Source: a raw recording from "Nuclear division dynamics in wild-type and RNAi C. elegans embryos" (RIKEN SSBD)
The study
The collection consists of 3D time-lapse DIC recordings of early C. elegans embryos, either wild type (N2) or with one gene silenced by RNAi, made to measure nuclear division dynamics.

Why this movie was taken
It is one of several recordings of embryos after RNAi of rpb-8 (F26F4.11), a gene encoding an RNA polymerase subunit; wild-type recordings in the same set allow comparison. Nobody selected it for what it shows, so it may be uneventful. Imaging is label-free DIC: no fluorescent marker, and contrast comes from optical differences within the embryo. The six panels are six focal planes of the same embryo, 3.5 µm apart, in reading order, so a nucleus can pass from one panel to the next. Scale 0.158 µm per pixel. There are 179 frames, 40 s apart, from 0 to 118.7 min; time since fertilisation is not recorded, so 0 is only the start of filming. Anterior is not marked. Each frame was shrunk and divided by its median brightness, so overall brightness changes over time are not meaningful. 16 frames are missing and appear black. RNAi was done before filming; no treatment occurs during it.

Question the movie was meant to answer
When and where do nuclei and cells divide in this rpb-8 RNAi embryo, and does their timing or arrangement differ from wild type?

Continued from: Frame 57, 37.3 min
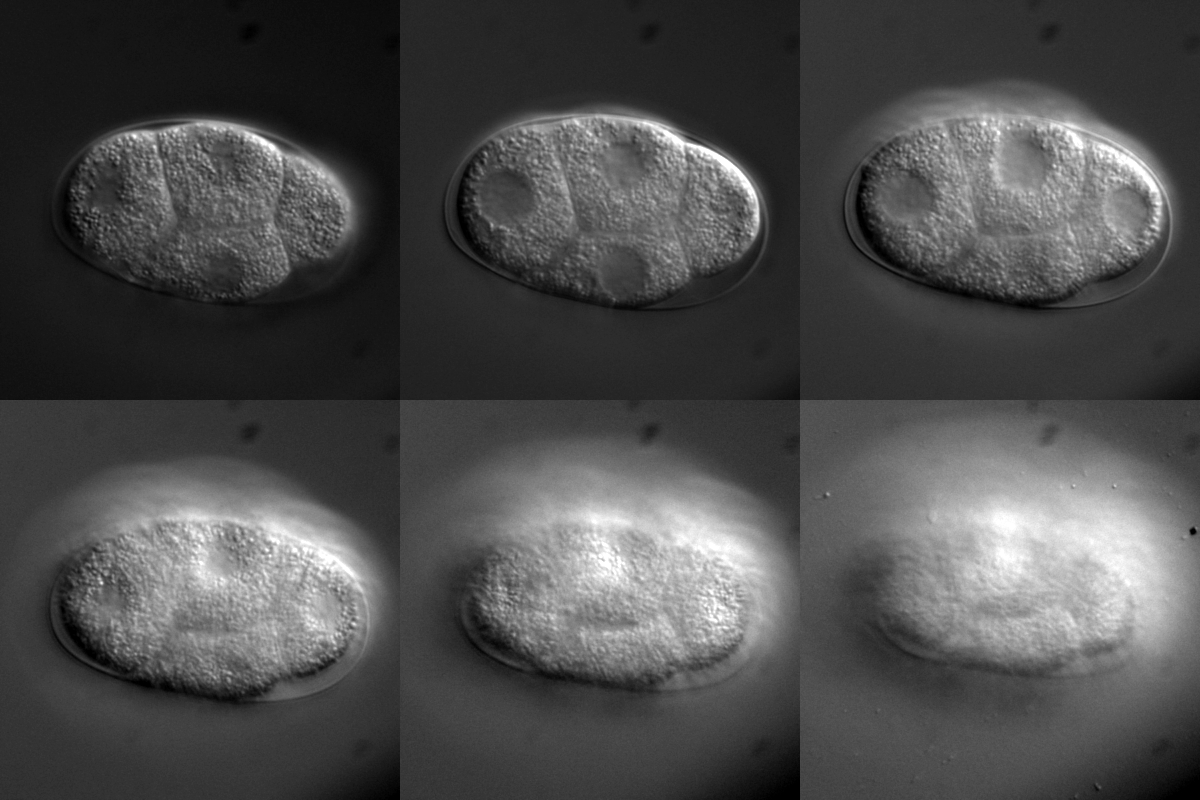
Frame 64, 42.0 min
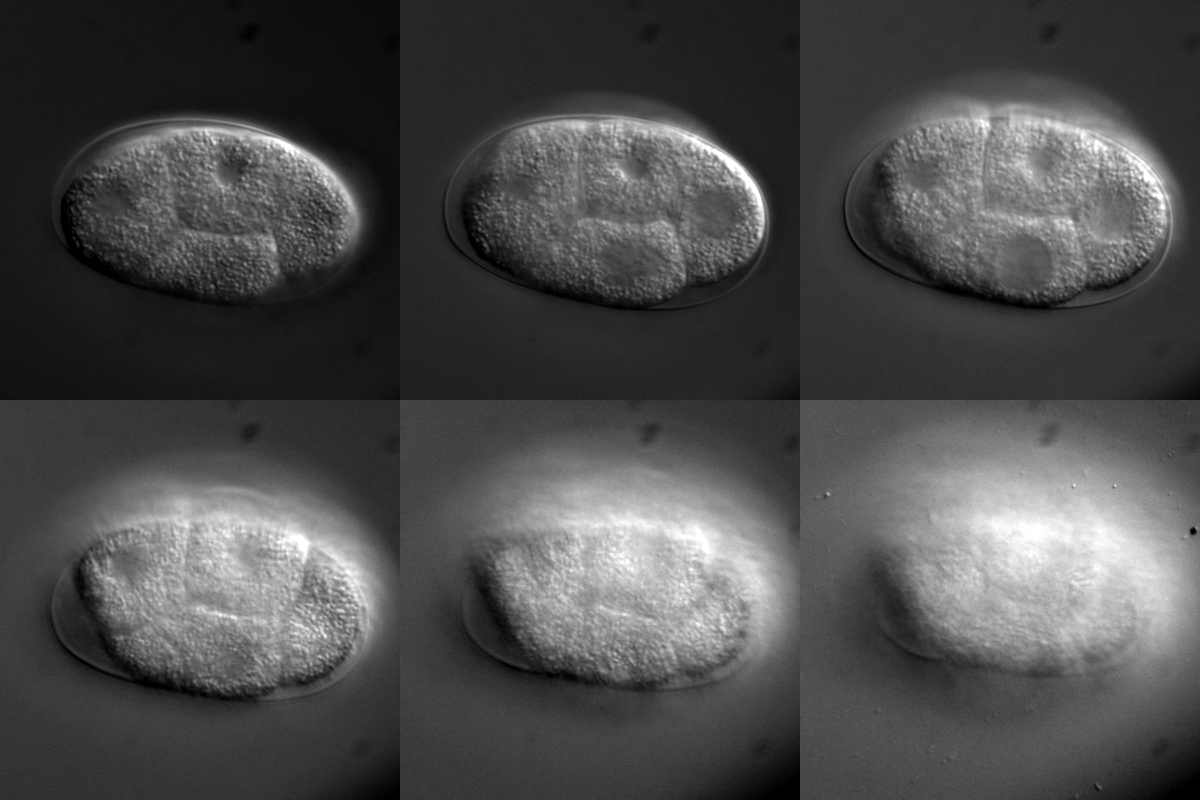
ABa and ABp have entered mitosis together, while EMS and P2 remain in interphase or prophase. The AB daughters' large, smooth nuclei lost definition between 38.7 and 40.0 min, consistent with envelope breakdown, and gave way to smaller, granule-poor patches. By 42.0 min, ABp's patch recurs at nearly the same place through about four planes, as expected of a spindle seen end-on, and ABa's does so less clearly. In wild type, both cells divide roughly left–right, so these are probably spindles lying along the viewing axis; their poles and any furrow are hard to see, and cytokinesis is not demonstrated.

EMS and P2 keep broad, oval nuclei, preserving the AB lead. EMS's nucleus now sits deeper and P2's somewhat shallower, so focus drift alone cannot explain both. ABa also withdraws from the anterior shell in deeper planes, probably as mitotic shape changes push the cells past one another.

Breakdown about 12 min after AB furrowed is not an obvious delay after rpb-8 RNAi.

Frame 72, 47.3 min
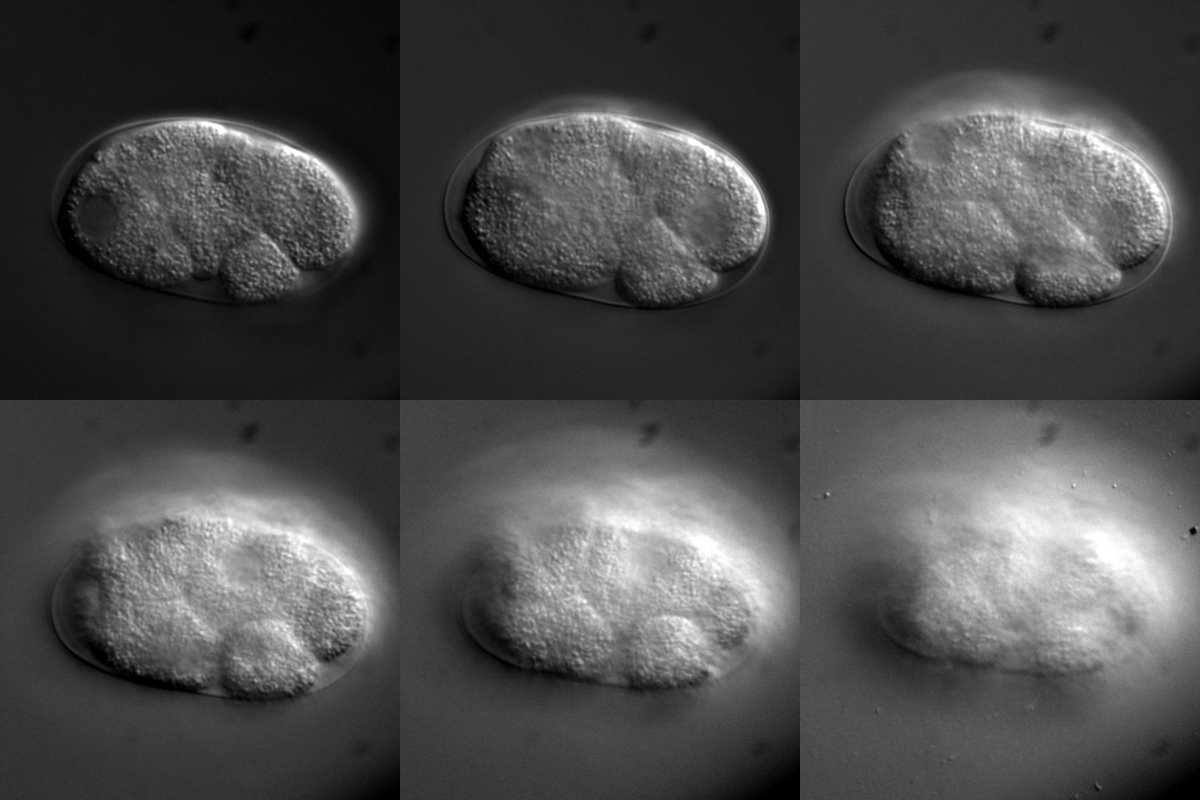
EMS has divided lengthwise into an anterior MS and a posterior E, while P2 is still undivided. EMS's nucleus gave way to a granule-poor zone that lengthened along the long axis between 44.0 and 45.3 min, consistent with a spindle. A ventral notch already separated the daughters at 46.0 min and was deep by 46.7 min, with E bulging against P2. In wild type, MOM-2/Wnt and MES-1/SRC-1 signalling at the P2 contact orients this spindle and specifies E as gut precursor.

ABa and ABp have probably completed left–right divisions: smooth nuclei re-form at different depths, near the anterior pole in the shallowest plane and at anterior and posterior dorsal sites deeper in the stack. A deep anterior lobe that swelled by 44.0 min and later merged with the cell outline was probably a dividing ABa daughter, though a bleb is possible.

P2's oval nucleus persists, so the AB–EMS–P2 order looks wild type after rpb-8 RNAi. E matters most for what follows: its daughters normally have an unusually long cycle, and in embryos that fail to specify gut they tend to divide early (PMC4152275).

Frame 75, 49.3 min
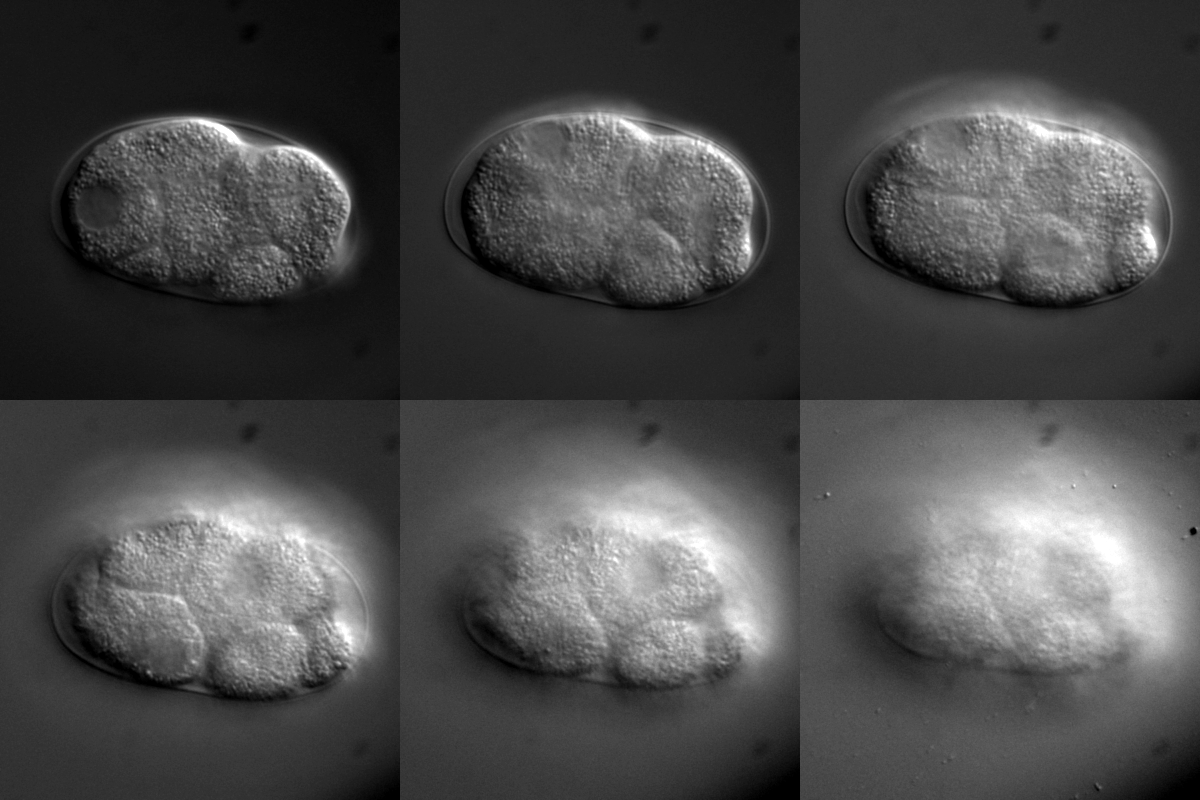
P2 is now dividing last, and unequally, bringing the embryo to about the eight-cell stage. Its nucleus lost definition between 47.3 and 48.7 min, consistent with envelope breakdown, while P2 rounded and the dorsal cleft with its ABp-derived neighbour deepened. By 49.3 min a notch cuts the posterior surface, separating a larger dorsal lobe, the future C, from a small ventral lobe against E, the future P3. Complete abscission is not shown. In wild type, P2 reverses its polarity with help from MES-1 and SRC-1, placing the germline daughter beside E, and this arrangement looks preserved.

P2 furrows roughly 3 min after EMS and 20 min after P1, so rpb-8 RNAi has not obviously disturbed the lineage's order. Smooth nuclei have re-formed in E by 48.7 min and in MS by 49.3 min, as both cells broaden and settle against their neighbours. These give a starting point for timing E's own division, which will produce the two daughters whose long cycle is the transcription-sensitive one.

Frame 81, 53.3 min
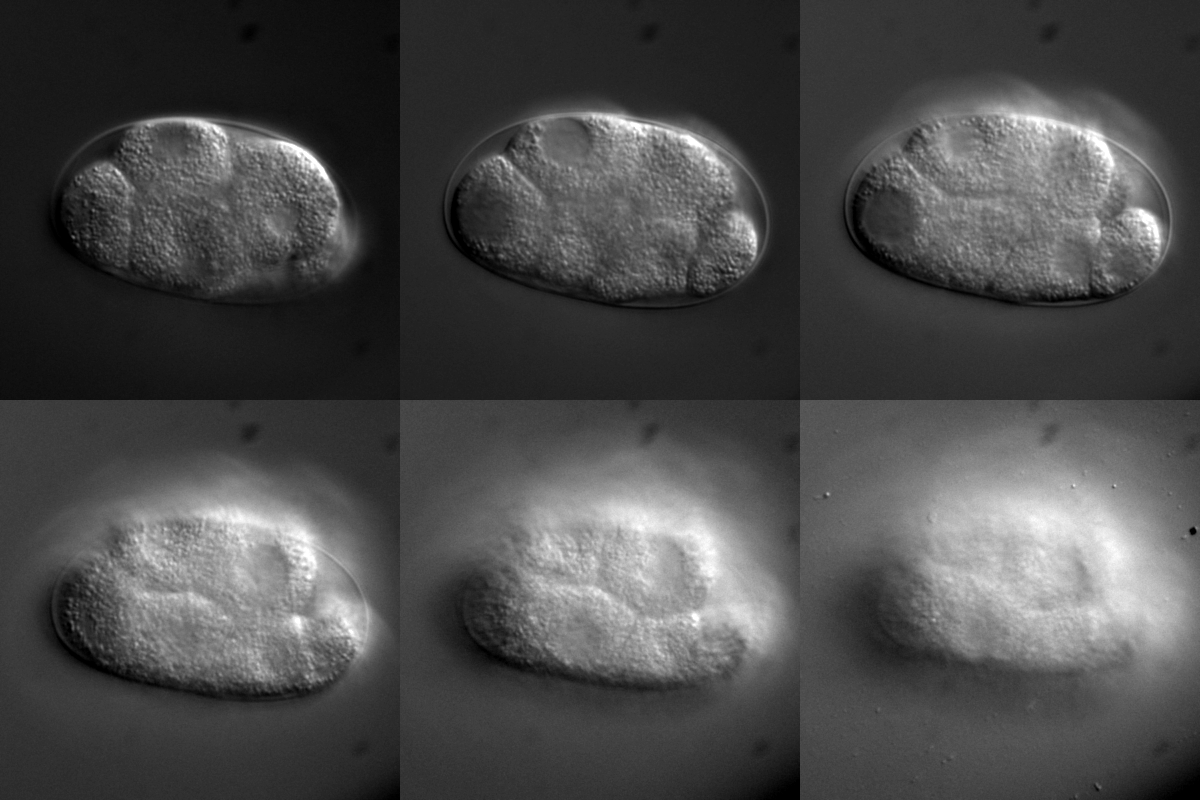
P2 has finished cleaving, and the eight cells are now in interphase and packing together. P3 pinched into a separate sphere at the posterior pole by 50.0–50.7 min, and a continuous boundary now divides it from its neighbours. A small, smooth nucleus has re-formed in the larger dorsal sister, C; P3's is not clear.

The ventral notch between MS and E filled in by about 51.3–52.0 min, and the dorsal cleft in front of C became shallower, while P3 has begun to flatten against its neighbours. This repeats the compaction seen after P2 formed, probably as cortical tension pulls cells onto their HMR-1 contacts once mitotic rounding ends. The anterior AB-derived cell rounded away from its dorsal neighbour; their nuclei shifted to deeper and shallower planes respectively, so the cells moved relative to one another and focus drift alone cannot explain it.

AB-derived nuclei are large and intact, and I see no E or MS mitosis, as expected this early in the cycle. The sharper test of rpb-8 RNAi, the cycle of E's daughters, is still a division away.

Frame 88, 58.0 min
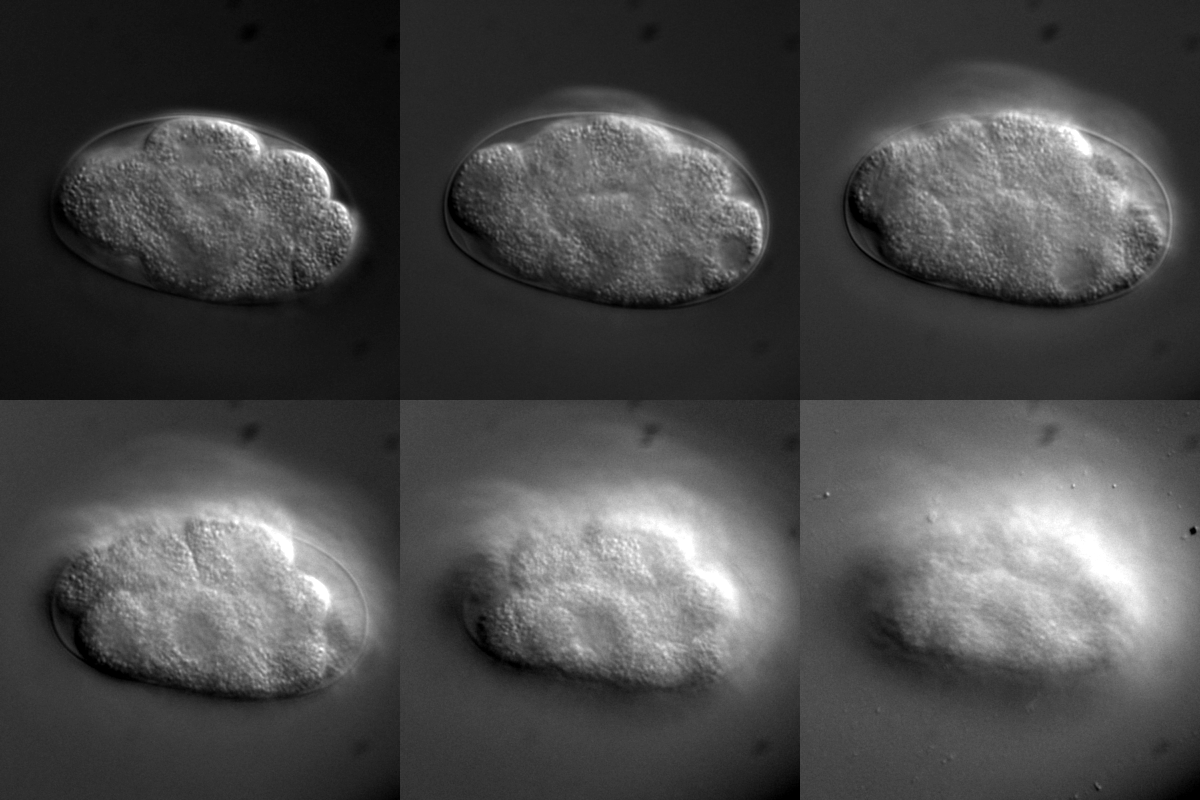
The four AB granddaughters have gone through mitosis almost together and are now in cytokinesis. Their large nuclei lost definition between about 54.7 and 56.0 min in the anterior cell and its dorsal and posterior neighbours, consistent with envelope breakdown, as the anterior cells drew away from the shell. By 57.3 min a notch cut the anterior surface and a cleft entered the dorsal side; at 58.0 min a curved boundary sets off an anterior lobe and the dorsal cleft is deeper. Some boundaries remain ambiguous, so eight complete AB cells are not proven.

Breakdown came roughly 16 min after the previous AB round, against about 14 min before that, a modest slowing like wild type's. Oval nuclei persist in E and probably MS, preserving the AB-first order. Loss of RPB-8 has therefore not visibly stalled replication or mitotic entry, which probably still run on maternal products.

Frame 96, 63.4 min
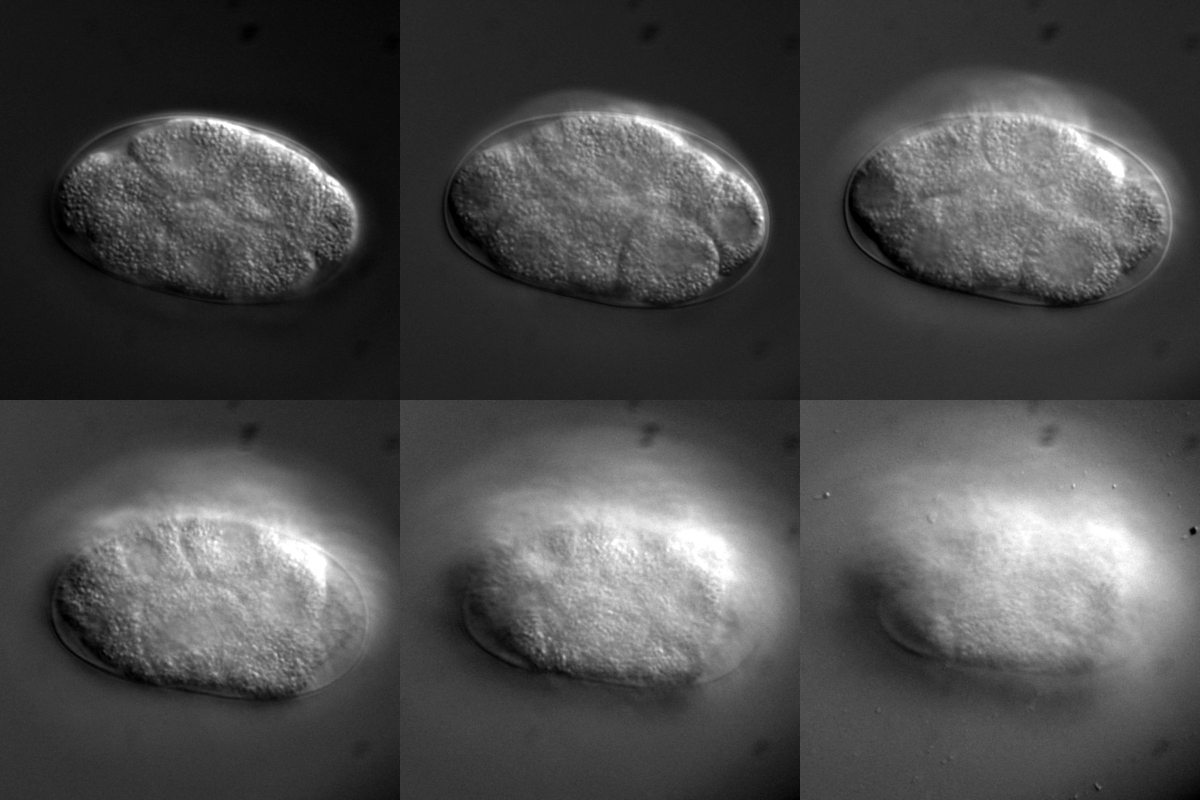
The AB lineage has finished another division round, and the endomesoderm is now probably entering mitosis. Clearer boundaries separate the anterior and dorsal AB-derived cells by 58.7–60.0 min, and smooth nuclei are visible in some dorsal cells by 63.4 min. Their surface clefts flattened mainly between 58.7 and 60.7 min, as did a rounded anterior lobe deep in the stack. This repeats the post-mitotic compaction seen in earlier cycles. Not every daughter can be counted, so a complete 12-cell embryo remains likely rather than proven.

MS keeps a conspicuous central nucleus until about 61.4 min, but by 63.4 min it has lost definition, consistent with envelope breakdown. E has rounded into a sharply bounded ventral cell, and its nucleus is also less distinct, suggesting prophase or early mitosis; neither cell has visibly furrowed. P3 keeps a small nucleus at the posterior pole.

Entry about 17 min after EMS division, with P3 lagging, still resembles wild type after rpb-8 RNAi. E's coming division will start the more informative daughter cycle.

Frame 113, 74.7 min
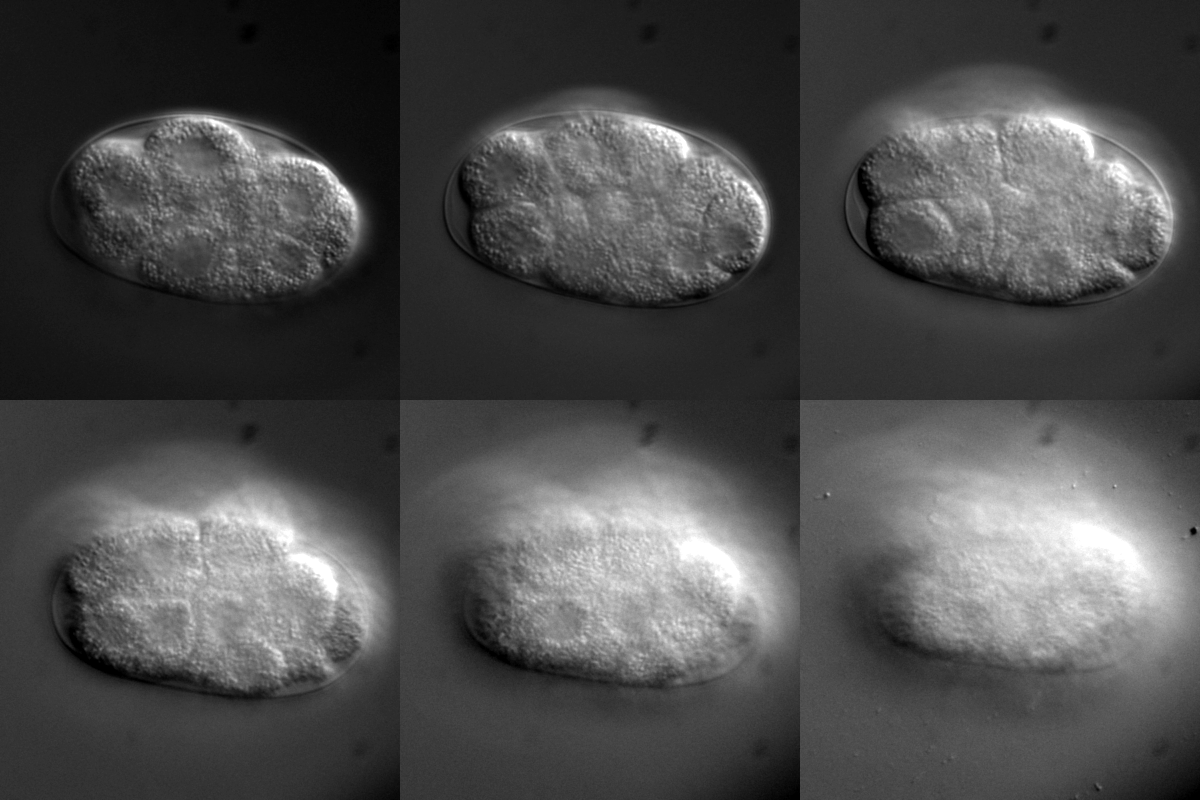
The endomesoderm has divided, and the AB lineage is entering its next mitosis. E stretched at 65.3 min and was cleft at 66.0 min, about 20 min after EMS, leaving a posterior daughter, Ep, and a larger-looking anterior one, Ea; smooth nuclei re-formed in both by 68.0 min. MS probably cleaved at about the same time, as a deep ventral notch opened by 65.4 min, but crowding prevents me from assigning its daughters.

A large posterior-dorsal nucleus, probably C's, was sharp at 68.0 min and had faded by about 70 min, out of step with the AB cells, and a nucleus was back in that region by 71.3 min; C has therefore probably divided too. P3's nucleus is still smooth at the posterior pole at 74.7 min, so the germline cell lags, as in wild type.

AB-derived nuclei were large and smooth from 69.4 to 72.7 min. By 74.7 min several had softened as their cells rounded up, deepening the dorsal clefts and widening the anterior gap. This fits late prophase or envelope breakdown. The cycle is about 19 min, against about 16 before, a gradual lengthening also seen in wild type.

E's daughters now begin the useful rpb-8 test: in wild type they cycle for about 42 min and ingress before dividing (PMC4152275). Neither ingression nor early division is evident yet.

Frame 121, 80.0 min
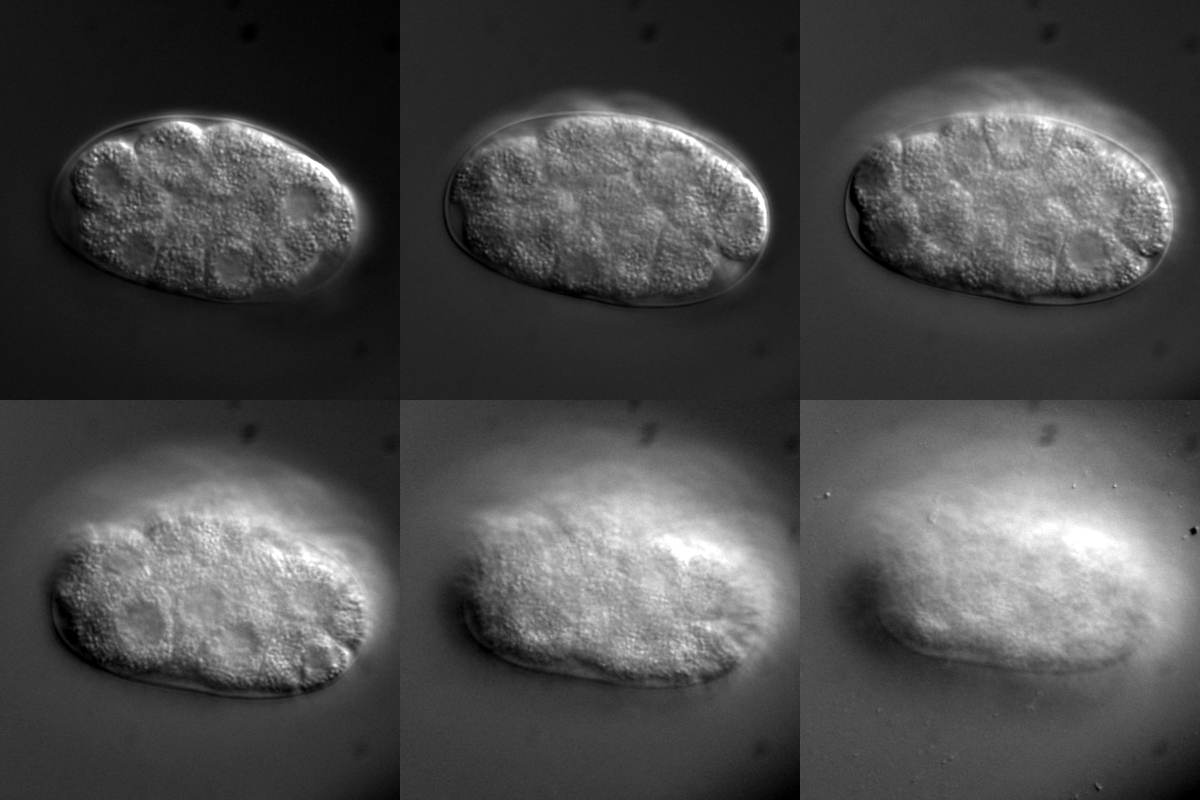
The AB lineage has gone through another largely synchronous mitosis, probably from eight cells toward sixteen, and P3 has probably divided. The large dorsal and anterior AB cells gave way to narrower lobes with new boundaries by 76.7 min, when several small dorsal bulges stood out. Smooth nuclei reappeared in the smaller cells from 78.0 min and are clearest at 80.0 min, while the dorsal clefts became shallower. Not every AB daughter can be counted.

P3's nucleus, smooth at 74.7 min, lost its outline by 75.4 min. At 78.0 min a rounded cell with a smooth nucleus stands at the posterior pole, with a much smaller one just ventral to it; a compact nucleus is visible in the small cell by 78.7 min. This fits an unequal division into D and the germline founder P4, about 28 min after P2 cleaved, although the furrow itself fell in a gap between frames.

Other nuclei outlasted the AB round, including a large one deep in the anterior-ventral region, probably MS-derived, and a posterior-dorsal one, probably C-derived. The two smooth nuclei that re-formed when E cleaved are also intact, in neighbouring posterior-ventral cells, so Ea and Ep have neither divided early nor yet left the ventral side. Lineage-specific timing is thus still present after rpb-8 RNAi.

